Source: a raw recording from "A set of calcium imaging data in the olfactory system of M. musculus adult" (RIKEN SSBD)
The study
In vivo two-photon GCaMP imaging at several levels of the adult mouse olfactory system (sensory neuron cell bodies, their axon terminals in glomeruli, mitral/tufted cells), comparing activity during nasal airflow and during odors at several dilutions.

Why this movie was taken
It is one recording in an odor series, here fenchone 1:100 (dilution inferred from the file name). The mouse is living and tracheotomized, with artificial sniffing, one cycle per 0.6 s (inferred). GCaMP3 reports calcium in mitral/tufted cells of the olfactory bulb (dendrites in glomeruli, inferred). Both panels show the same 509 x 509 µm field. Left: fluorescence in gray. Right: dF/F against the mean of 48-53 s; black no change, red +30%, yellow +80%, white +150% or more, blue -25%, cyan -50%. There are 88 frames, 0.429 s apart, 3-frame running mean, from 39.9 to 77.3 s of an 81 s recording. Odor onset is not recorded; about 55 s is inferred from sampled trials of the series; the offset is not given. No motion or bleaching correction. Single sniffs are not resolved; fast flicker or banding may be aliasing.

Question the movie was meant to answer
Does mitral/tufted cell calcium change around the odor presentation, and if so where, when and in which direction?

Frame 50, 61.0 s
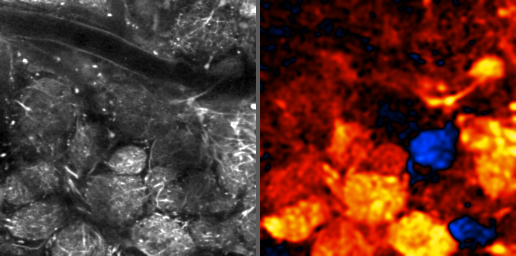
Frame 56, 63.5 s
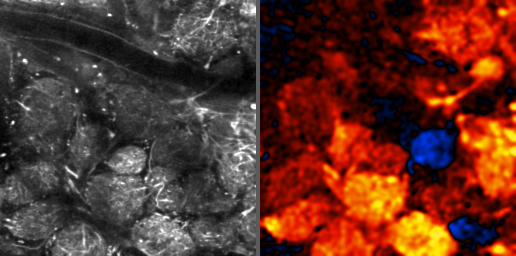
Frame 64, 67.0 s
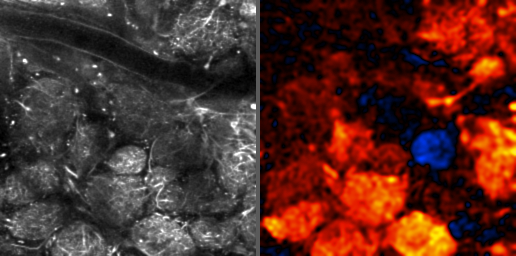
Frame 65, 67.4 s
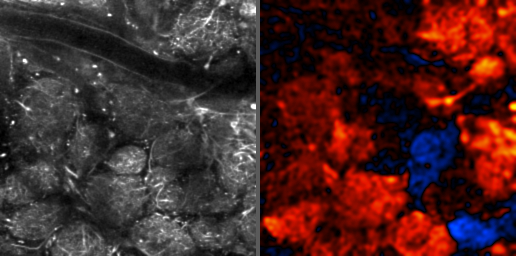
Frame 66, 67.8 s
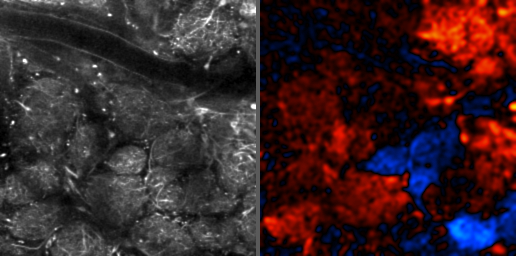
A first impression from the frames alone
Glomerulus recruited about 6 s late, with activity that outlasts the likely odor offset. Seen: this glomerulus stays below +10% through the first 5 s of the response. It rises steeply from about 61.0-61.8 s, reaches +30-45% by 63.1 s, and holds near +32% to 77.3 s while other tufts collapse at 67.4-68.3 s. The earlier notes report the same late rise in two repeat trials, from a similar resting brightness. Known: GCaMP3 kinetics are too fast for this delay, and glutamate can build up over many sniffs in some glomeruli. Inference: slow recruitment, disinhibition or a self-sustaining recurrent state in the tufts could produce a near-plateau that ignores odor offset. A plateau that survives loss of drive resembles a latched state more than a weak sensory response.

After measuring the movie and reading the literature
One glomerulus switches on late, stays on
In three of three repeats of one odor in one field of view, one olfactory glomerulus brightened later than its strongly responding neighbours, abruptly in two repeats and gradually in one, and was still bright about 10 seconds after those neighbours had switched off.

The tests that would settle the mechanism cannot be run on these files: there is no blank trial, stimulus record, sensory-terminal signal or calcium-insensitive channel, and only about ten seconds follow the inferred odor offset. What follows concerns one glomerulus in one field, seen in three trials of one odor.

The olfactory bulb sorts odor signals into glomeruli, where mitral and tufted cell dendrites receive sensory input. In this field strongly responding glomeruli brighten at about 55.4 s and collapse near 67-68 s. One glomerulus, across the large surface vessel, does not follow them. Its region brightens by up to 20% early, but mostly in dim pixels and in step with neighbouring tissue. With that shared light subtracted, the early tuft signal is between zero and 9%, depending on the reference. In the main trial the trunk and branches then brighten within about two seconds, and the region stays at about +41% with no measurable decline.

Late recruitment and persistence occur in three of three trials. The steep step occurs in two of three; Fenchone_5 climbs slowly and is still rising at the end. In all three trials the tiles that are both late and persistent lie in this glomerulus, 11 of 215. Persistence alone is not unique: a structure at the top right corner responds at once and also stays up.

The images are three-frame running means, smoothed, and shown without motion correction. Averaging spreads a step by less than a second and cannot create a delay of six seconds or a ten-second plateau. The excerpt hides how the activity ends, and the dF/F scale is approximate. Focus change is unlikely but not excluded: reference spots change by up to 0.12 at the step and 0.25 overall, and the pattern correlation drops; a gain change explains 46-53% of the spatial change and blur only 5-8%.

The explanation I favour, untested here, is delayed recruitment of output cells into prolonged firing. The nearest paper I opened reports that brief odors erratically trigger long bursts in rat mitral cells. Slow or late-peaking responses have also been imaged. What is left as new is a whole glomerulus doing so late, by step or by ramp. The nearest papers by title, on persistent discharge and odor afterimages, could not be read, nor could the source paper.

The main rival is continuing sensory input: odor may build up and linger in the mucus, or glutamate release may facilitate. The similar late levels (0.36-0.46) hint at a common active state, but the ramp and the overshoot in Fenchone_6 speak against a clean latch. Varying odor duration, or imaging sensory terminals in the same glomerulus, would decide.

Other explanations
1. Slowly facilitating or lingering sensory input. For: facilitating and slowly decaying glutamate signals match M/T calcium, and Fenchone_5 looks like a ramp. Against: steps of about 2 s at variable latency and a flat tail. Likelihood 0.33.
2. Focus or tissue displacement. For: falling pattern correlation, vessel-edge change, and spots that move by up to 0.12 at the step, largest in Fenchone_6. Against: confinement, gain over blur, sub-pixel drift. Likelihood 0.06.
3. Out-of-focus light from neighbours. Explains most of the early rise; neighbours are falling or flat at the late rise. Likelihood 0.02 for the late part.
4. Spontaneous slow burst. Against: after onset in 3 of 3 trials, absent in the 15 s before. No blank, so not excluded. Likelihood 0.04.
5. Disinhibition. At odor offset: rejected as the trigger in 2 of 3 trials, where the rise precedes the collapse by 4-5 s; in Fenchone_5 half plateau falls at 67.8 s, so offset could contribute there. During the odor, as neighbours adapt: possible contributor, included in the circuit class above.
6. Post-odor rebound as in the suppressed glomerulus. Different time course.

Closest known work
NEAREST OPENED: PMC4254087, rat mitral cell recordings. Same: brief odor often triggers long bursts, erratic within and between cells, outlasting the odor; in-vitro bistability is cited as a possible basis. Differs: single-cell spikes, asynchronous between neighbours, no glomerular imaging, cycles of about 100 s. Left as new: the whole-glomerulus, seconds-late step or ramp with persistence, in one glomerulus.
PMC8059884 (opened): facilitating and prolonged glutamate signals onto M/T dendrites, correlated with calcium. Differs: 2-4 s odors; no variable-latency step in the passages read. It cites Matsumoto 2009 (odor-induced persistent discharge of mouse mitral cells) and Patterson 2013 (odor afterimage), the closest titles, neither read.
PMC3761593 (Patterson 2013): not in the open collection.
PMC4219419 (opened): responses to long odors, many peaking after 3 s, some persistently rising, some with slow decay. Differs: cell bodies; no step and latch in the passage read.
PMC8474650 (opened): slow-rise and off responses in some M/T glomeruli. Differs: repeated pulses.
PMC3610170 (opened): awake trials vary with sniffing; here sniffing is artificial (inferred).

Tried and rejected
Drift, saturation and blur as main causes of the rise: rejected. Neighbour haze: accepted for the first seconds only. Offset disinhibition as trigger: rejected in 2 of 3 trials. The claim of the same late rise in both repeats: corrected. My first wording that nearby spots stay within 0.15: withdrawn, excursions reach 0.25. Persistence as unique to this glomerulus: rejected, a corner structure also stays up. Two last searches were refused because the allowance was spent, so the literature check is incomplete.

